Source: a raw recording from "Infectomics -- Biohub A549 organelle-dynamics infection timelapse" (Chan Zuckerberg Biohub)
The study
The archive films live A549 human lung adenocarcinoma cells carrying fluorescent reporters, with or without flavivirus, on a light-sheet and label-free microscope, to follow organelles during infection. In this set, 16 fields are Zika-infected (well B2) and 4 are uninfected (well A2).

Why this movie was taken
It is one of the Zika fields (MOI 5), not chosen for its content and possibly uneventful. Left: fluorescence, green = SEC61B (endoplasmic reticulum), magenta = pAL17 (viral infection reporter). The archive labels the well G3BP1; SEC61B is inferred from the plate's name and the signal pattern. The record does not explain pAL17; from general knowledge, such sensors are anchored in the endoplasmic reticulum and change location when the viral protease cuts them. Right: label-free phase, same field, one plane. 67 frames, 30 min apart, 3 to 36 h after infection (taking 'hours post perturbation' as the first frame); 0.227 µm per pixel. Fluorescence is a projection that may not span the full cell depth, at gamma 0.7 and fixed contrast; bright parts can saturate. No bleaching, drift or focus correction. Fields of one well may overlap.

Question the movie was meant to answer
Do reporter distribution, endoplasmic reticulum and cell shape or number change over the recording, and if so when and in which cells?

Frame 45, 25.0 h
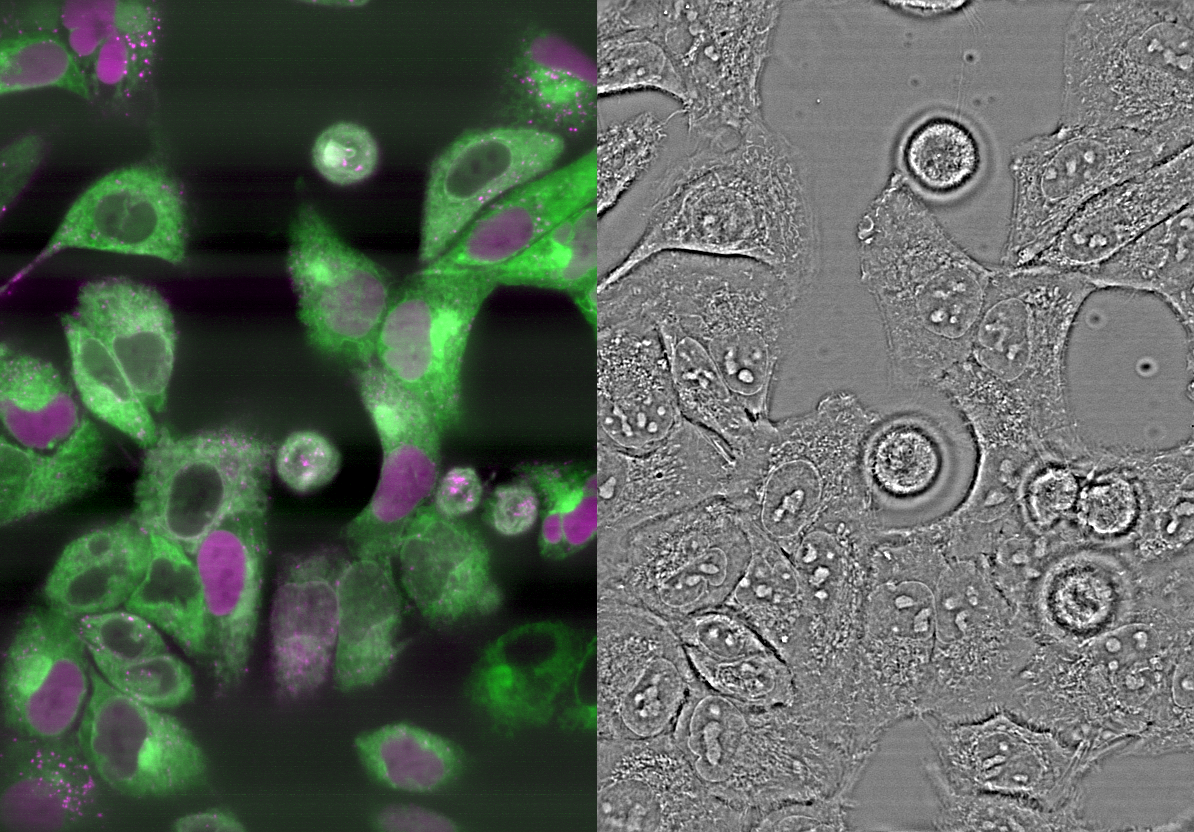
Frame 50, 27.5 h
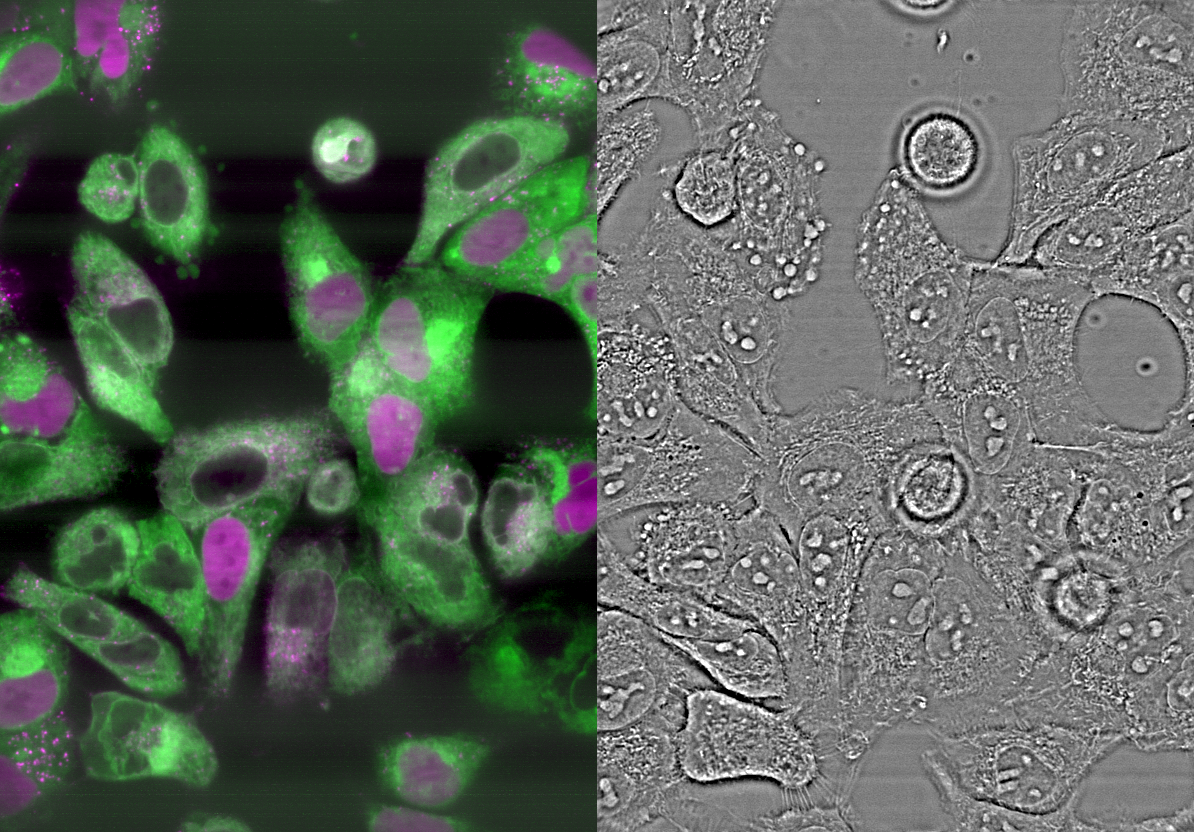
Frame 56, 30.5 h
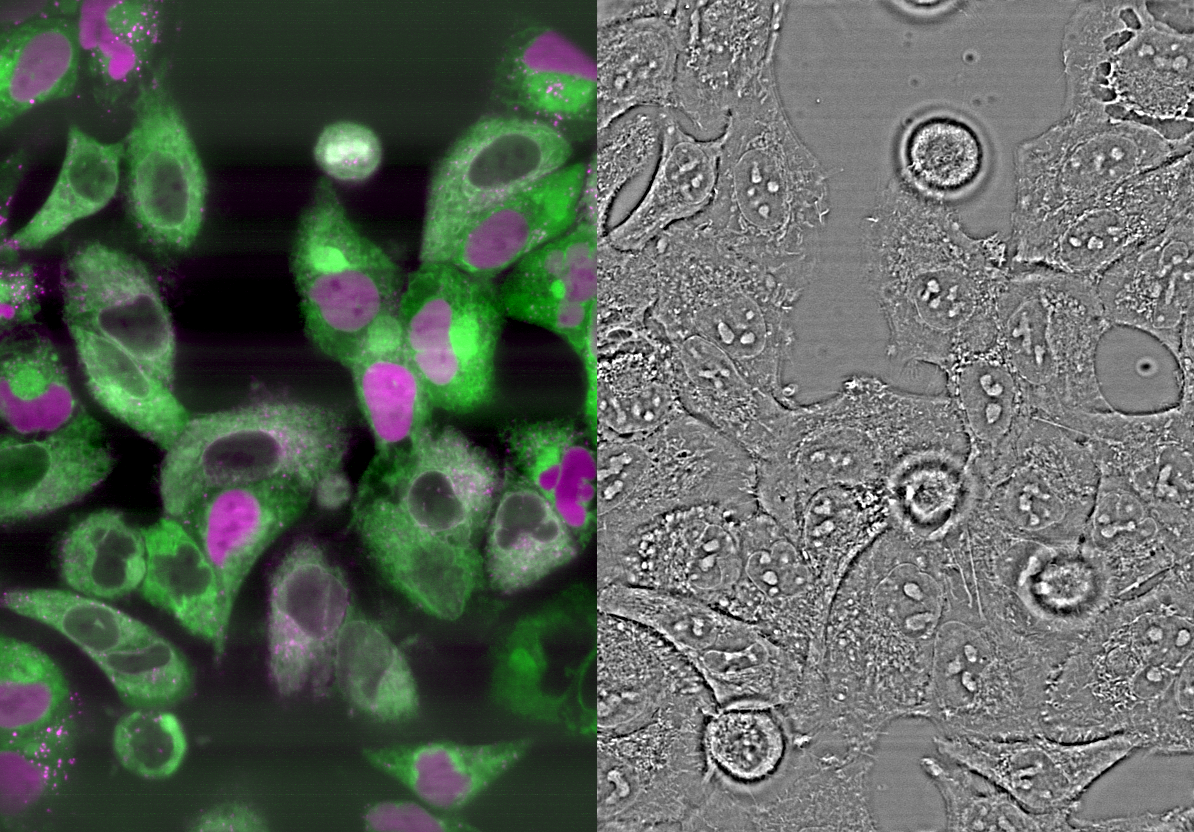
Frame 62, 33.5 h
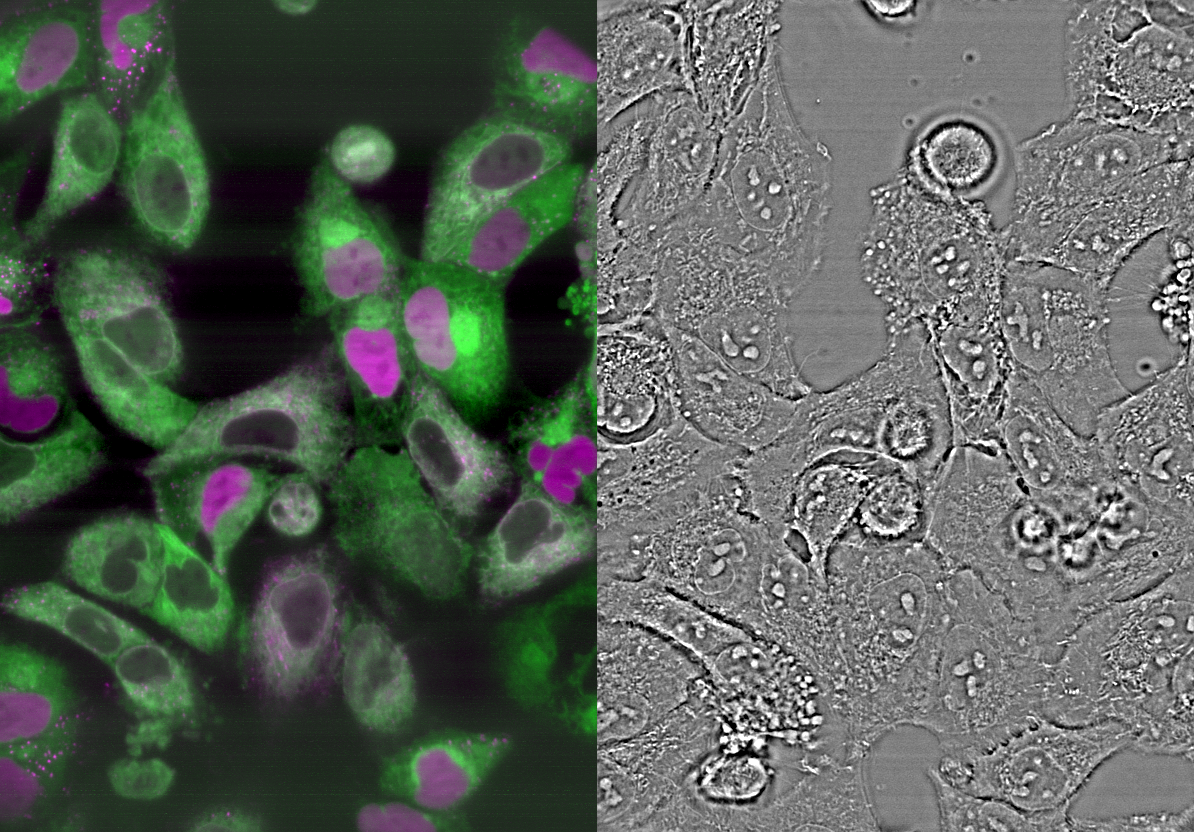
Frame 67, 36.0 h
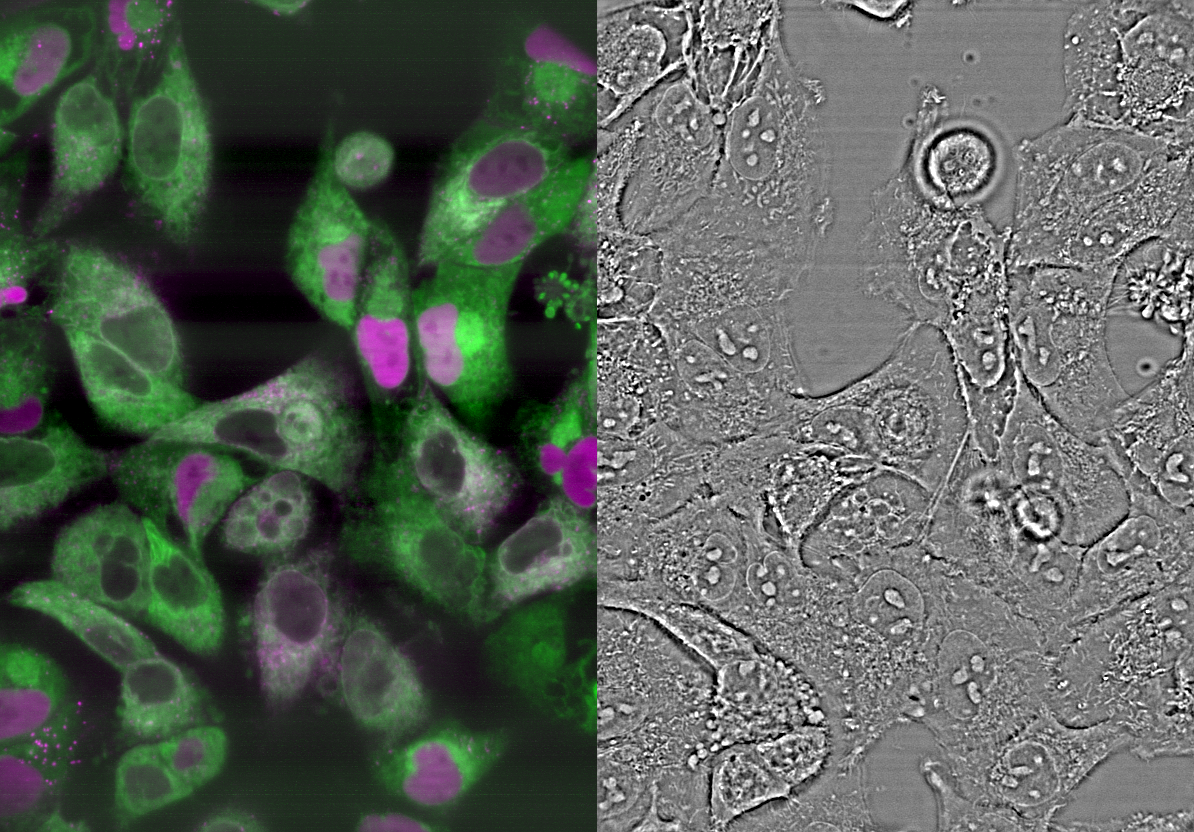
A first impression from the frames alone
A dense ER mass persists through mitotic delay, disappears, then the cell divides without it. Seen: the SEC61B patch, present from about 23 h, does not disperse on rounding at 28 h. It forms a bright crescent against one side, fades between 31 and 32 h, and the cell splits by 34.5 h. Neither daughter shows a comparable mass by 36 h. Inference: mitosis may dismantle or redistribute a replication compartment, and a stiff ER mass might delay spindle positioning until it loosens. The round cell may instead have risen out of the fluorescence slab, hiding the mass.

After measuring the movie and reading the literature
Infected cells can divide with membrane clump kept
In one cell of a Zika-infected well a dense clump of endoplasmic reticulum went out of view during a six-hour mitosis, but two of the three clearly clump-bearing cells followed through division kept theirs, divided in about two hours and at first had most of it in one daughter, so losing the clump is not a general rule.

The deciding tests could not be run: the full-depth fluorescence volume and a viral marker are not available. What follows rests on projections of three clear cells from one well.

Zika gathers the endoplasmic reticulum into a dense body beside the nucleus (known: a check, passages read). The first reader saw one cell enter mitosis with such a body, stall, lose it and divide without it, and proposed that mitosis dismantles the body and that the body delays the spindle.

The sequence is largely real. The mass brightens from about 23 h, the nuclear envelope appears to break down between 27.0 and 27.5 h, and the round cell carries a bright crescent until 30.5 h. Two bodies appear at 33.5 h and neither daughter has a comparable mass. The loss is not gradual: the peak falls from 0.93 to 0.51 in one frame, rebounds to 0.74, then drops to 0.41, with a small spot on another side an hour later. The dark chromosome zone fills in over the same frames. A projection that misses part of a turning or rising round cell could produce this, and I slightly favour that. A stationary patched cell also dims by about half. Against me, whole-cell signal changes little across the loss and the flattened daughters lack the mass, so real dispersal stays open.

The generalisation fails on the count. In field_B_2_003003 two cells with strong masses divide in about 2 and 1.5 h and the mass is visible through mitosis: 2 of 3 clear cells keep it, 1 loses it. Bright-ER sum soon after division is 251 vs 26 and 1103 vs 241. This is not lasting in case A, where bright sums are 64 vs 78 by frame 46, and case B's mass looks broken up at frame 38 before reforming. Case B also soon shows a focus in the second daughter.

Delay is likewise not tied to the mass: 1 of 3 is slow, and patch-free cells in the main field stay round for 3-12 h or more (supplied sheets; fate not followed). Three control mitoses took 1-1.5 h. Infection, light or culture stress were not separated.

Unequal sisters are not proven specific to infection: two control pairs differ 1.04-1.16 fold in total, but a patch-free pair in a Zika field differs 1.68 fold, and one control pair has a small one-sided blob.

Seen: persistence and initial inequality in two cells. Untested: identity, mechanism, frequency. Unequal inheritance is known for aggresomes (PMC1750924, abstract only); I found no flavivirus report.

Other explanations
1. Real dispersal of the mass into the general ER during a long mitosis (~35%). For: total 836 to 764 over frames 56-59 while the median rises; no mass in daughters; A's inherited mass loosens (peak 0.66 to about 0.45); an ER-bright Zika cell in field_B_2_000000 breaks into many clumps in mitosis (frames 29-32). Against: A and B keep a mass; rebound at frame 58; the projection does not conserve signal. A 6 h mitosis may permit what 2 h does not; untested.
2. Bleaching or focus drift as sole cause (~10%). For: a stationary cell dims by half. Against: one-frame drop and rebound.
3. Loss in blebs or to a neighbour (~5%): blebs at frames 62-63 are not bright.
Separate question, delay: mass delays the spindle (~10-15%). For: crescent against the chromosome zone; a field_B_2_000000 cell with a small bright spot on rounding (frame 30) stays round to the end, although the spot is inconspicuous two frames later. Against: A and B divide in 1.5-2 h; patch-free cells are long rounded; the main cell divides 1.5-2.5 h after the loss. Three control mitoses took about 1-1.5 h.
4. Ordinary mitotic ER condensation: bright mitotic ER occurs in a control (frame 37), but the main cell's mass precedes mitosis by about 5 h.

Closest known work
Nearest opened: PMC10754076 (passages only): live imaging of flavivirus ER clusters that grow, merge and converge into perinuclear main replication compartments. Same: dense perinuclear ER mass in Zika infection. Differs: the word search for mitosis, mitotic and daughter returned no passage on cell division; 'division' there means splitting of compartments, called rare. Left as new: the mass's fate through cell division, in 3 cells.
Not opened (abstracts or openings only): PMC7708840, Zika makes dense tubular ER matrices in the central ER. PMC13517270, NS3 drives a Zika compartment-like structure. PMC1750924, aggresomes pass through normal mitosis to one daughter; same logic, different structure, no virus. PMC13337110, normal mitotic ER redistribution ensures symmetric inheritance. PMC5180086, Zika mitotic abnormalities in neural progenitors.

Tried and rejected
Automatic daughter segmentation failed for most pairs; case A and the main pair were redone with hand-drawn dividing lines and case B with a vertical line whose masks take in slivers of neighbours. Case B saturates, so its bright sums are lower bounds. Sister total-ER ratio as an infection test: rejected; controls 1.04-1.16 (2 pairs) but a patch-free pair in a Zika field 1.68, near A and B (about 2). Bright-pixel asymmetry as an infection test: rejected; one control pair has a small one-sided blob, 23 vs 234, and its mother had a small bright spot beforehand. Daughter nuclear lobing caused by the mass: rejected; uninfected daughters are lobed too. Other Zika mitoses: one patch-free, two ambiguous, one cut by the frame edge.

